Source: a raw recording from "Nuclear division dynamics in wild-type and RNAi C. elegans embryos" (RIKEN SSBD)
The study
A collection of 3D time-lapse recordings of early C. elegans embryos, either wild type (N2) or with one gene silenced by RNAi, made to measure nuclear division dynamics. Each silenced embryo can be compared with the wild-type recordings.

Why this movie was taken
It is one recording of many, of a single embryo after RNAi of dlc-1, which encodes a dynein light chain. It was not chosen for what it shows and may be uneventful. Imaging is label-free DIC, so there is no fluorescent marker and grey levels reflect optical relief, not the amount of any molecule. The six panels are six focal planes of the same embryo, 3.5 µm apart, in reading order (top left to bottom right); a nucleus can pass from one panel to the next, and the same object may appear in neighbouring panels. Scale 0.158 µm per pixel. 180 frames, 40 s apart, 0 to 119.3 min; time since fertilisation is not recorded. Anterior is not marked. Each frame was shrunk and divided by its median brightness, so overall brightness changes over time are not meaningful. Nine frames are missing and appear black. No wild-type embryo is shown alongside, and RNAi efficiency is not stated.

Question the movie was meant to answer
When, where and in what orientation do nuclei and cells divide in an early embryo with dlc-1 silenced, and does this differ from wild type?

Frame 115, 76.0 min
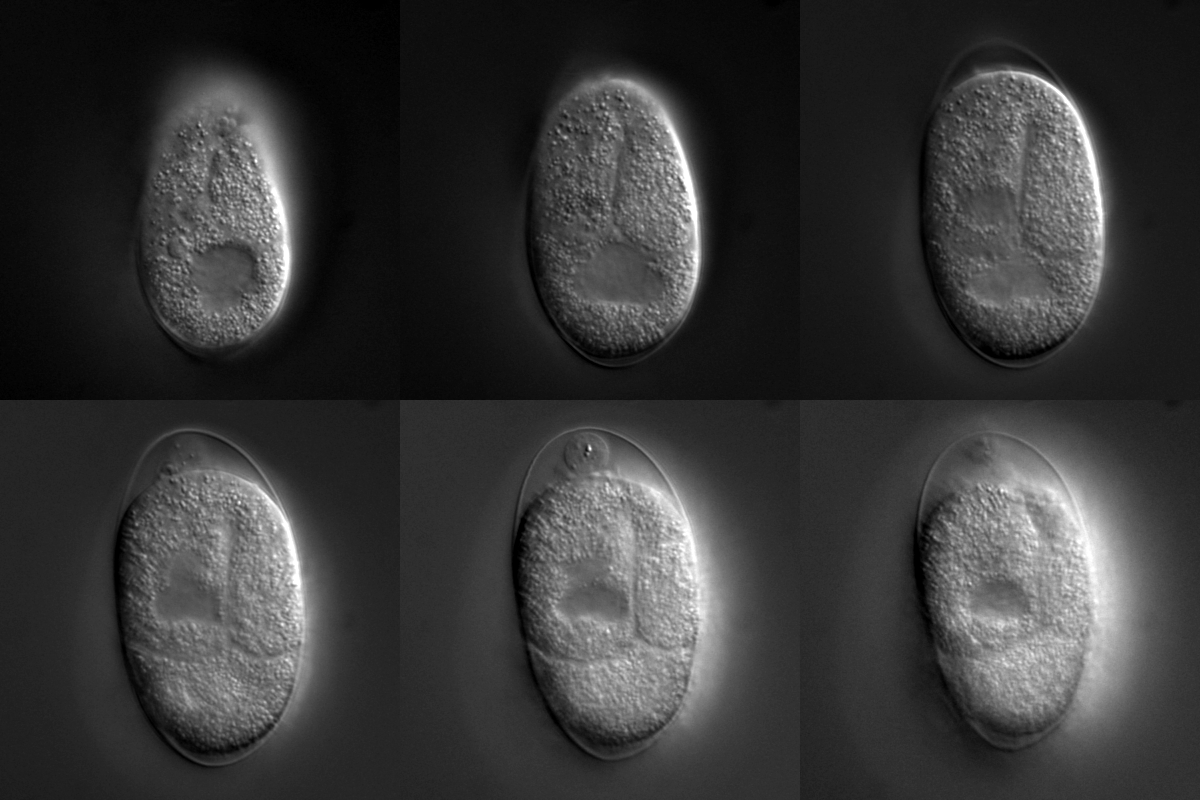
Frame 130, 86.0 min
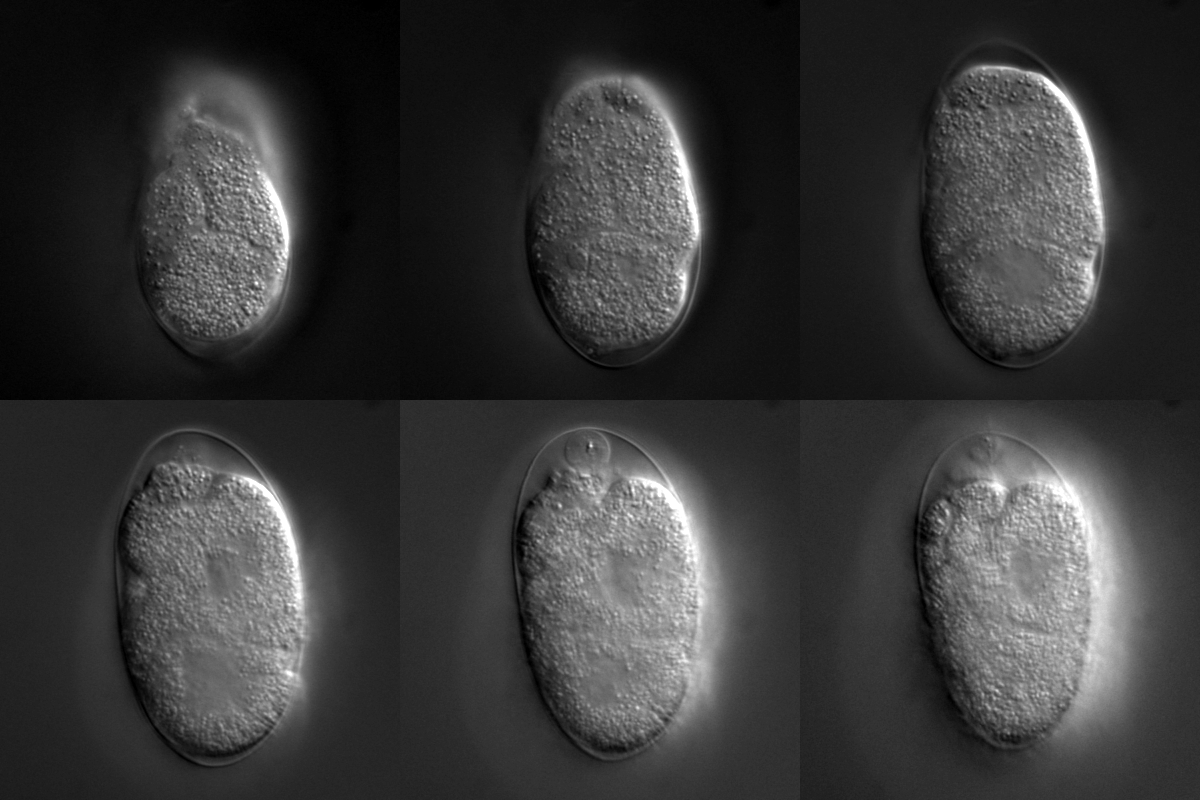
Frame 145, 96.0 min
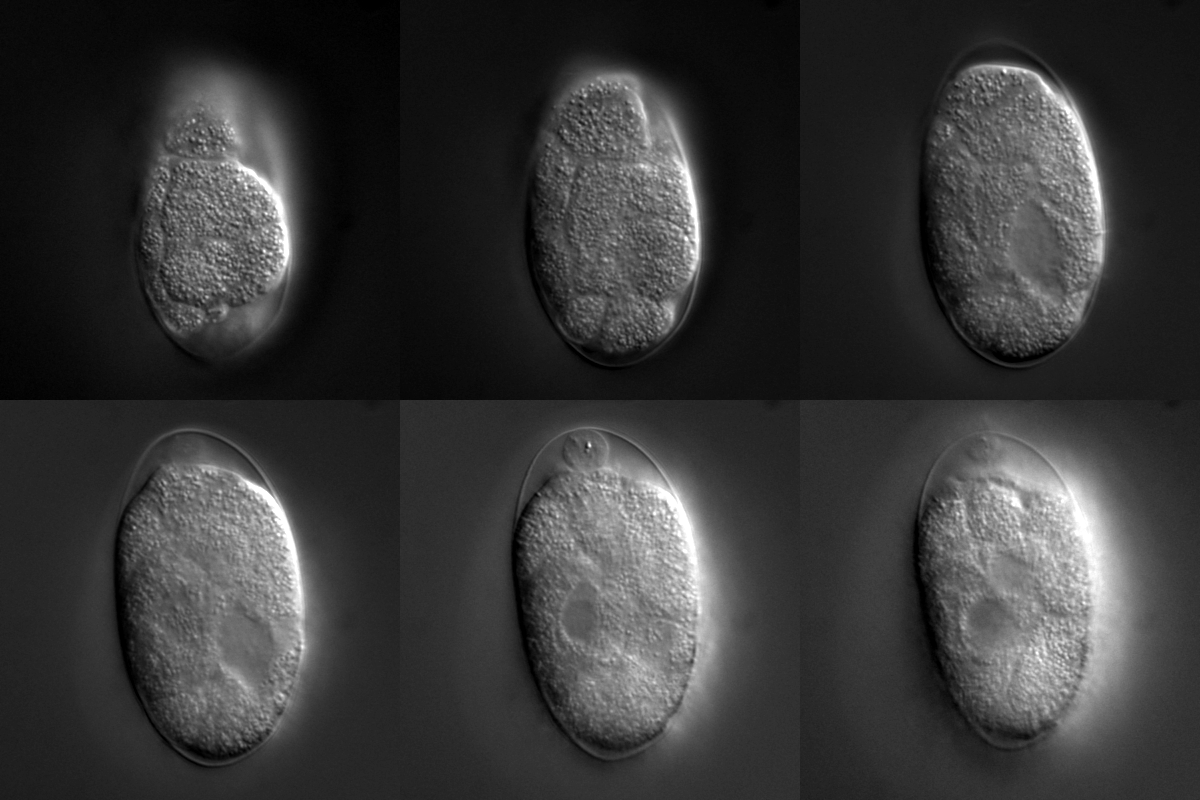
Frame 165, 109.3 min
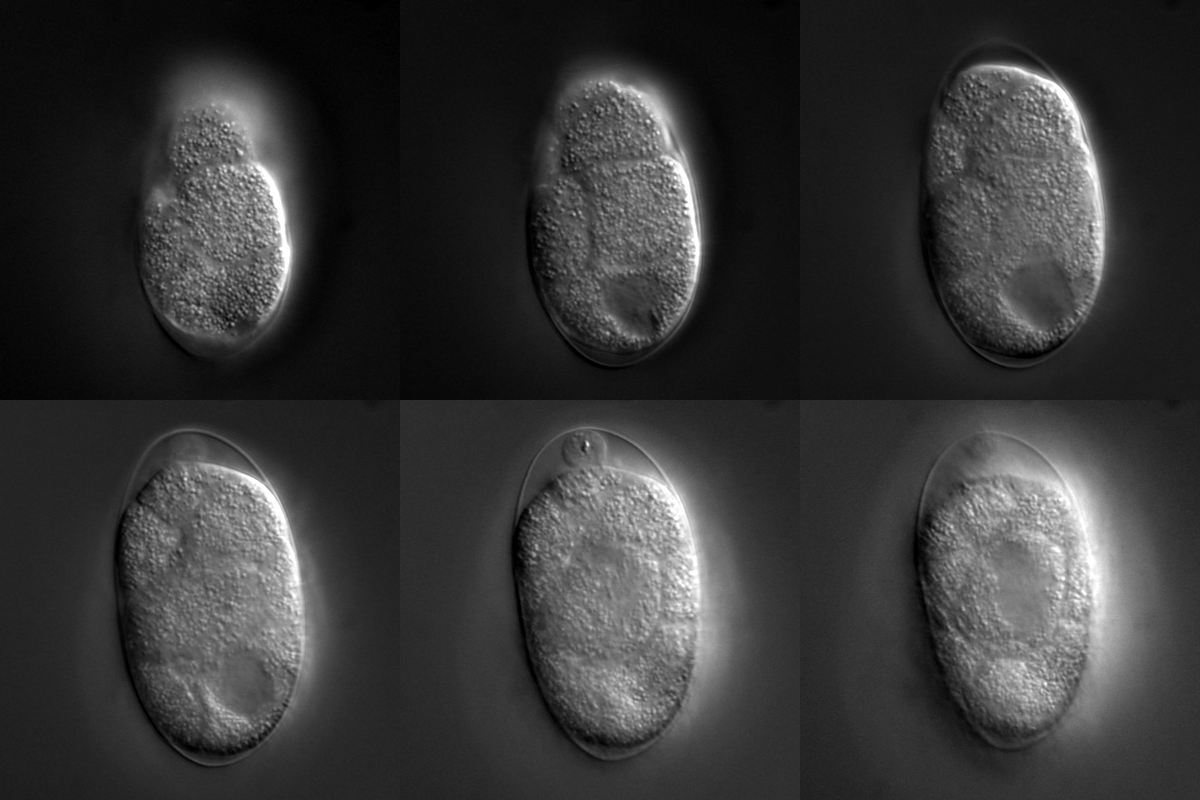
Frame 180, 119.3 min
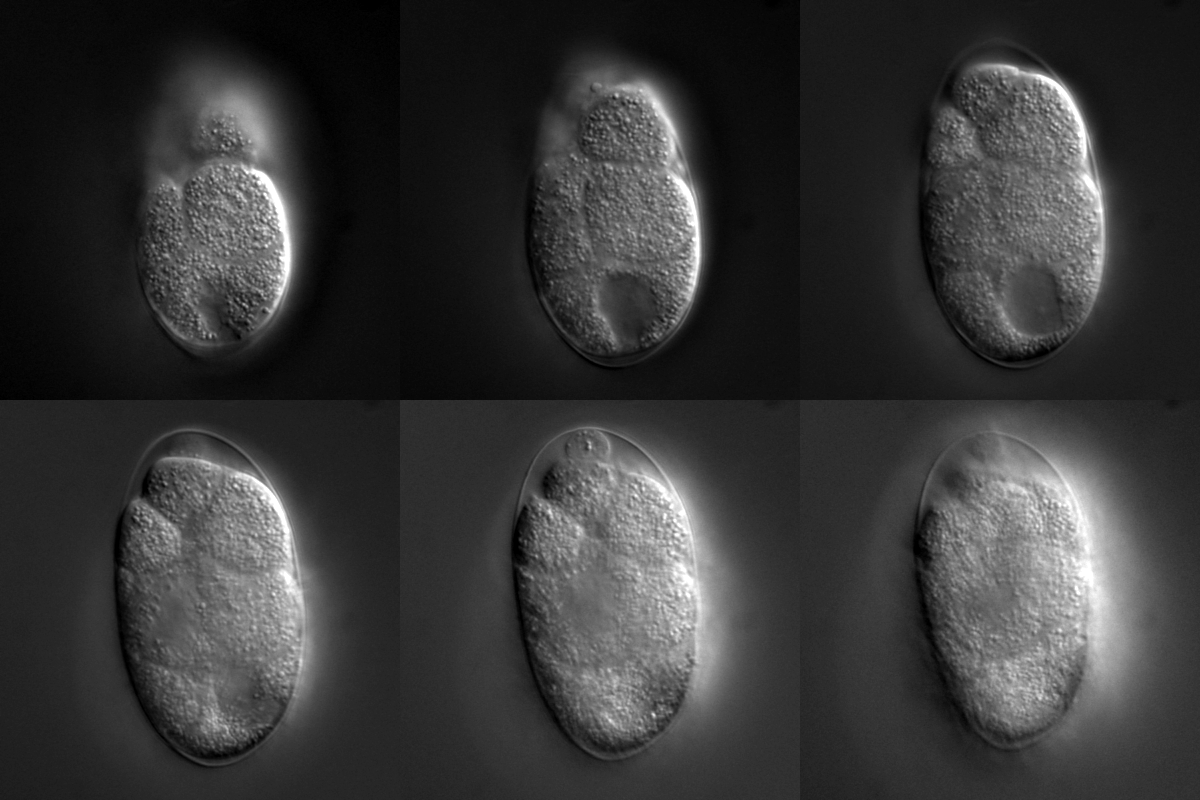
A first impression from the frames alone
One nucleus lags by at least 12 min, possibly because it lacks an effective centrosome. Seen: earlier breakdowns were nearly simultaneous, but the deep nuclear area loses its borders at about 107 min while the upper nucleus keeps a sharp edge to 119.3 min. Before the fourth mitosis the upper posterior region held one large nucleus, and afterwards apparently one again, whereas the deep region gave two. Established: in C. elegans, centrosomes and Aurora A promote timely envelope breakdown. Inference: besides a closed compartment, the upper nucleus may have been separated from its centrosomes, which would explain both the apparently absent separation and the delay. A larger DNA content or a slow wave in shared cytoplasm are alternatives.

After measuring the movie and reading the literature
One posterior nucleus outlasts its two neighbours
In one worm embryo treated to silence dlc-1, one large posterior nucleus was still intact at least 12 minutes after two neighbouring nuclei had dissolved, and some of that delay was already present because it had re-formed later from the previous division.

The cause is untested: no centrosome, DNA or membrane marker, one dlc-1 embryo, and a recording that ends before the late nucleus dissolves.

What is seen is a timing difference. Early cleavages in this embryo fail or regress, leaving a few large nuclei in incompletely divided cytoplasm. In the last cycle, 1 of 3 visible nuclei, the posterior one, outlasts the deep pair. The pair is outlined at frames 146-158, abuts, and loses its borders at frame 161 +/- 1, 106.7 min; the rim score falls from 1.37 to 0.74 in two frames. The posterior nucleus still scores 1.25 +/- 0.04 over the last ten frames and is sharp at the end. The lag is at least 12.7 min. The planes are separate images taken together, so scaling or missing frames cannot create it; a move below plane 6 is possible but unlikely, as two planes change together while the clear area remains.

At the two earlier breakdowns examined there was no such lag, although at the second a boundary already lay between the regions. A boundary alone was therefore not enough. The posterior nucleus also re-formed later: its border appears at frames 141-145, the deep one at 131-137. That is about 8 min by the rim score but only 3-9 min with the uncertainty, since the control region rose at the same frames and a cell border runs alongside. Late exit thus supplies about a quarter to three quarters of the lag, and at least 3 min of extra interphase remains. The posterior region then showed one nucleus and its neighbour two.

A missing centrosome was proposed. A monopolar spindle could give both a long mitosis and one nucleus, but nothing here shows centrosomes, and part of the delay arose at exit. I favour, at about 50%, compartments that stopped sharing a clock plus a defective posterior mitosis. Published work gives posterior or germline-lineage cells a stronger checkpoint and later mitotic entry. In the two wild types timed by eye, P1 lags by about 2-3 min and P2 by 4-6 min: same direction, smaller. Later P3 lags were not timed, so ordinary posterior asynchrony is not excluded.

The dataset record does not mention the event and the source paper was not found. The nearest paper opened is PMC13104992; what is left as new is one dlc-1 example of late re-formation followed by late breakdown.

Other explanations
(a) No effective centrosome at the posterior nucleus (first reader), about 15% as main cause; untested. For: one visible nucleus before and after; centrosomes help breakdown and dynein loss can detach them (established knowledge). Against: 0 of 2 earlier breakdowns lagged, and part of the lag arose at mitotic exit. A monopolar spindle could still explain both.
(b) Normal posterior asynchrony alone, about 20%. For: P1 and P2 lag in 2 of 2 wild types timed, and P-lineage cycles are strongly size-dependent. Against: >= 12.7 min exceeds those lags and the preceding breakdown was near-synchronous; PMC4309120 finds mitotic duration roughly constant between lineages. P3-like lags, known to be longer, were not timed, so this is not excluded.
(c) Higher DNA content or size, about 6%. The nucleus is large (fitted radius about 26 px, 4 µm); ploidy unmeasured.
(d) Deep pair only fused or moved out of focus, about 6%. Two nuclei abut at f158-160 and the stack ends at plane 6. Against: borders go in both planes 5 and 6 within about 2 frames while a granule-free area stays in view.
(e) Slow wave in shared cytoplasm, about 3%: breakdowns in the earlier continuous cytoplasm were near-synchronous.

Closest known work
Nearest opened: PMC13104992 (preprint, passages). Checkpoint activation, including monopolar spindles after zyg-1 RNAi, delays germline-lineage cells longer than somatic ones. Same: longer mitosis in a posterior cell. Differs: marked nuclei, identified cells, no dlc-1, no late breakdown. Left as new: only the one-embryo dlc-1 example, with late re-formation followed by late breakdown.
PMC7859328 (opened): AB-P1 asynchrony of about 2 min from PLK-1, cyclin B3 and the replication checkpoint. Same direction, smaller lag.
PMC4309120 (opened): P-lineage cycle length depends on cell size, through interphase rather than mitosis.
PMC10355831 (opened): breakdown begins near centrosomes; cites Portier 2007 for centrosomes and Aurora A. Portier 2007 (PMC2973840) itself was not readable.
PMC10627822 (opened): sister centrosomes separate without a nucleus; dynein-dependent spacing is in its abstract. No breakdown timing of this kind in the passages read.
PMC10488725 (opened): pronuclear lamina disassembles asymmetrically by seconds; differs in scale and stage.
PMC9772925 (abstract only): dlc-1 RNAi and P granules, no division timing.

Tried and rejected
Texture contrast (disc versus ring) stayed high in mitotic areas and could not mark breakdown. A free rim search locked onto the eggshell edge. Contrast-enhanced sheets overflowed 8 bits and were remade. The tracked rim score dates the deep breakdown at f161 and posterior re-formation well, but not the earlier posterior breakdown, and dates deep re-formation only weakly because its control rose at the same frames. An earlier wording that two thirds of the lag came from late re-formation was withdrawn: the range is about a quarter to three quarters.
Could processing have made it? Planes are separate images, not a projection, and both groups are compared in the same frames, so median scaling, black frames and frame timing cannot create the lag. The 3.5 µm spacing and the end of the stack at plane 6 could hide a nucleus that moved deeper; the end of the movie cuts the lag short.

